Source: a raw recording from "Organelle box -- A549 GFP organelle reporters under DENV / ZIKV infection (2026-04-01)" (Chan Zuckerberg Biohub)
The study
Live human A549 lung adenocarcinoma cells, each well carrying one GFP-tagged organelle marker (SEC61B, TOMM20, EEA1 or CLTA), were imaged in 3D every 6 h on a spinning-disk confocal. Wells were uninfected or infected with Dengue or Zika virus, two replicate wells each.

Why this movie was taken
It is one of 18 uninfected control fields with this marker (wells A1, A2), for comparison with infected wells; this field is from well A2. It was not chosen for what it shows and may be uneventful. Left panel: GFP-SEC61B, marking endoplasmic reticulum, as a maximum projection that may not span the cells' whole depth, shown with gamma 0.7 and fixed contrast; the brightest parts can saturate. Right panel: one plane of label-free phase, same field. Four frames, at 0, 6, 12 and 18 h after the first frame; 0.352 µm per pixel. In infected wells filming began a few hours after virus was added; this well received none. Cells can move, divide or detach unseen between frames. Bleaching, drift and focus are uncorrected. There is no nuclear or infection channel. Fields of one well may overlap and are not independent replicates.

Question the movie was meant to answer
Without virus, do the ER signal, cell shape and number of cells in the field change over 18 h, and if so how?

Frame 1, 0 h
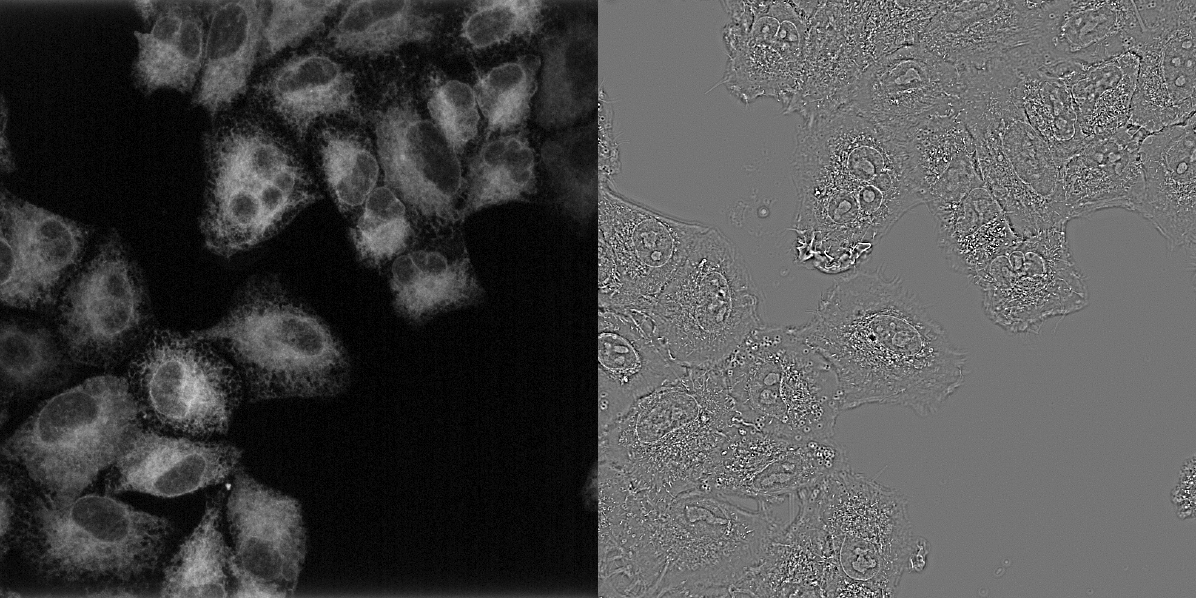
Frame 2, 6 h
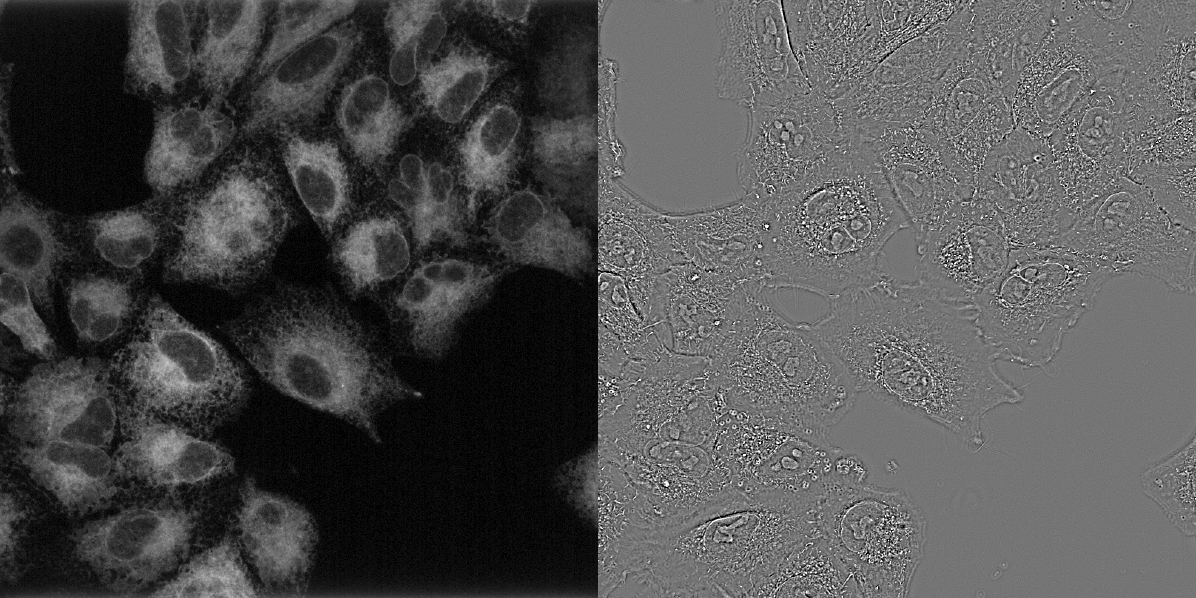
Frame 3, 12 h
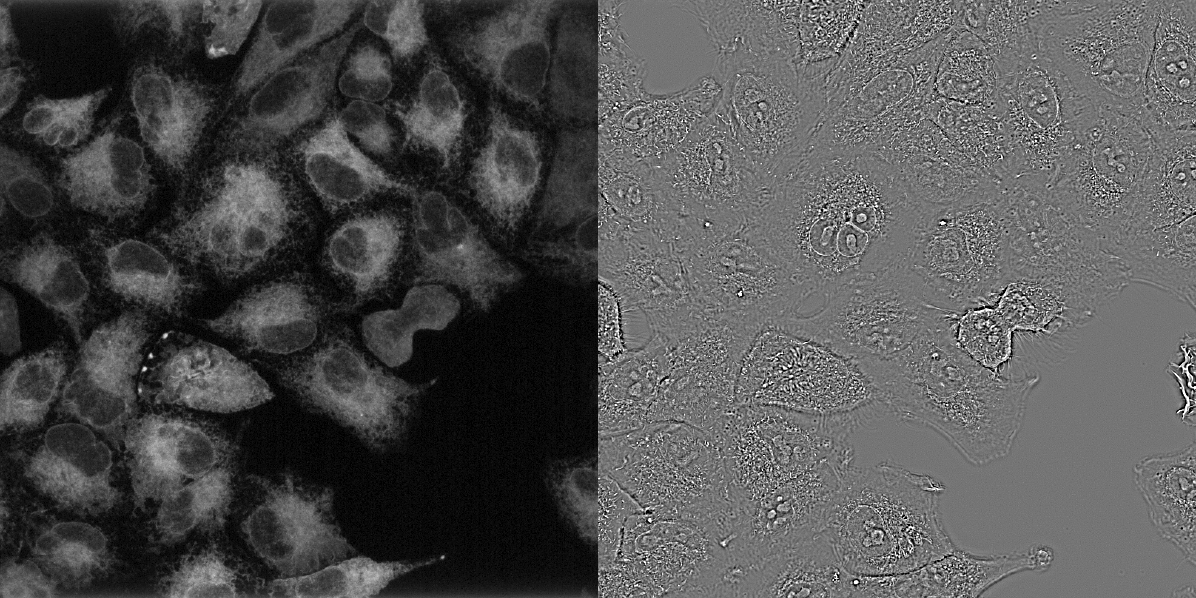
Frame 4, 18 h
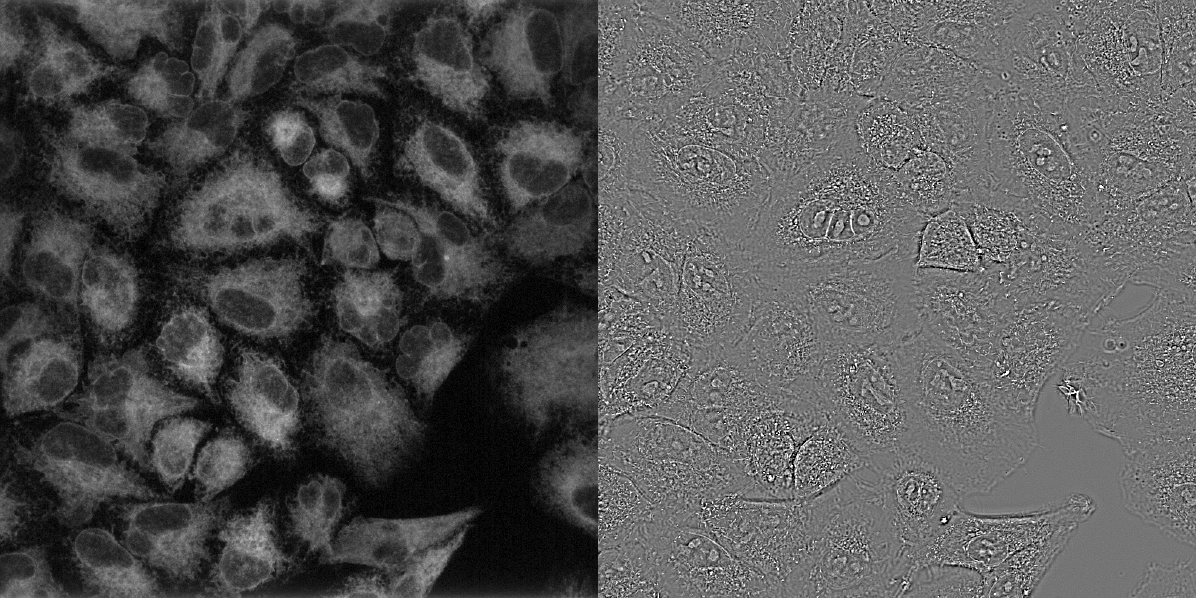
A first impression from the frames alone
A row of bright SEC61B spots marks one retracting edge of the swirled-ER cell, separated from the main ER; a second contracted cell has an edge patch. Seen: about four discrete spots follow a curved line close to the phase outline of the swirled-ER cell, with an ER-poor strip between them and the bulk ER. They lie on one side only. The second contracted cell has a bright patch on an edge. Neither is present at 18 h. Inference: ER may be pinned at remaining adhesions or ER–plasma membrane contacts while the rest of the network withdraws, and be recovered after division. Two examples in contracted cells argue weakly against random aggregates. The spots could belong to the neighbour's edge.

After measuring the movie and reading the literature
Bright ER dots along a dividing cell's edge
In one cell that looks as if it is starting to divide, four compact dots of an endoplasmic reticulum marker line one edge where most of the network lies further inside; single bright dots also occur at edges and tail tips of non-dividing cells, so the dots are not exclusive to division, although whether division makes them commoner could not be tested.

The claim rests on one cell, and two tests it needs could not be done: a per-cell rate for dividing against non-dividing cells (automatic counting failed), and any test of adhesion or membrane contact (no marker filmed).

What is seen: at 12 h one uninfected A549 cell without a nuclear outline, its ER swirled around dark rods, has four bright SEC61B dots along its left margin. They are 1.3-1.5 um wide, 5.8 to 27 times local background, up to three times mean bulk ER and unsaturated. They sit 0.35-1.8 um inside a dark phase line, 5-9 um apart, with the main ER 6.5-9.5 um away. Faint strands cross the strip, so they are probably not cut off. A dark gap separates them from the neighbour. None is present at 18 h.

The second example is weaker: a corner patch touching the bulk ER in a cell cut by the frame. It is not a replicate.

How often: a row occurs in 1 of 9 mitotic-looking uninfected cells, and any distal spot or patch in 3 of 9, the other two in one field of the same well. Bright dots are not exclusive to division. Outside one aggregate-bearing cell and one detached body, 16 bright maxima were found in four uninfected movies: 4 are this row, 2 the upper patch, 1 another mitotic-looking cell's tail, and 9 lie in cells not judged mitotic, 7 of them within 3 um of an ER-mask boundary. Against a purely generic edge effect, those 9 come from a much larger number of interphase cells, so enrichment in mitosis is possible. Against a mitotic rule, most dividing cells lack dots.

Best reading (about 0.5): peripheral ER is left compacted at a retracting margin. Retraction itself is inferred across six hours. Pinning at adhesions is a sub-case I cannot test; GFP-carrying edge vesicles remain a serious rival. The maximum projection could brighten ER at a steep edge or overlay different depths, though four separate round dots are not what it most readily gives. Recovery after division is unproven.

The record has no paper. The nearest work opened is PMC3632088, where STIM1-marked ER-plasma membrane junctions slide and dissolve as tails withdraw; PMC10917420 links such contacts to adhesions, and PMC4910015 shows caveolin-1 at the mitotic retracting cortex. What is left as new is one row of SEC61B dots on one mitotic-looking cell. The search covered open titles and abstracts only. I score this a new case of a known kind, modest interest.

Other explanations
1. ER pinned at remaining adhesions or ER-PM contacts (first reader; a sub-case of the best explanation), about 0.2. For: edge position, spacing of several um, published ER-adhesion links. Against: no marker; passive piling-up fits equally.
2. Edge vesicles or swellings (migrasome-like, blebs, lysosomal/ER-phagy bodies carrying GFP), about 0.25. For: compact, brighter than ER; vesicle clusters are at some tips in phase (main frame 3 (442,557), ZIKV2_0 frame 1). Against: faint strands reach the row; no clear phase vesicle at the four spots.
3. Neighbour's edge, about 0.1. For: neighbour within a few um. Against: spots lie on the inner side of the phase line with a dark gap beyond.
4. Unrelated GFP aggregates or debris, about 0.1. For: an aggregate-bearing cell and a detached body give 30 of 46 bright maxima. Against: four along one edge.
5. Imaging artefact, under 0.05. Saturation and single hot pixels excluded. The MAXIMUM PROJECTION could stack ER at a steep or folded edge into a bright dot, or place a spot from another depth over the edge; that is not excluded as a cause of the brightness, but does not readily give four separate round dots.

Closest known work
NEAREST: PMC3632088 (opened by passages), Dingsdale 2013: puncta marking ER-PM junctions (YFP-STIM1) in migrating cancer cells form near the leading edge close to focal adhesions, and slide and dissolve during tail withdrawal. Same: ER foci at the periphery of a retracting cell, later gone. Differs: STIM1, store-depleted migrating cells, minutes. Left as new: a SEC61B row on one edge of one mitotic-looking cell.
PMC10917420 (opened by passages): VAPA anchors ventral ER-PM contacts to focal adhesions. Same: candidate mechanism. Differs: motile Caco-2 cells, no rounding.
PMC4910015 (opened by passages): caveolin-1 at the retracting cortex in mitotic rounding. Same: one-sided mark on a retracting mitotic edge. Differs: plasma membrane, not ER.
PMC13337110 (opened by passages): ER redistribution on mitotic entry. Same: ER rearranged in early mitosis. Differs: passages read show no edge foci.
PMC12527913 (opened by passages): dense sheet-like ER at concave edges of Sec61beta-expressing MDCK cells. Differs: epithelial gap edges, not spots.
PMC9106588 and PMC10165398: abstracts only.

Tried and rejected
Loose top-hat detector: picks up ER texture (59-230 hits per frame in the frames printed before its output was cut); rejected. Strict isolated-spot test: 25 uninfected hits, 4 the swirled cell, 5 the detached body, 16 in other cells. It requires a dark surround, so it FAVOURS edges and its hits cannot show edge preference; it also misses patches touching bulk ER. A check dropped that rule. In its close-ups of the 16, most are at tips or borders, but (24,469) in uninfected1_6 frame 4 is not, and (452,150) in uninfected2_8 frame 4 is the tail of the aggregate-bearing cell. Automatic nuclear counting failed: only 6 marks in main frame 3, many obvious nuclei missed, some lobes marked twice; its total of 174 is not used. Frame-to-frame registration mixes cell movement with drift and was not used.

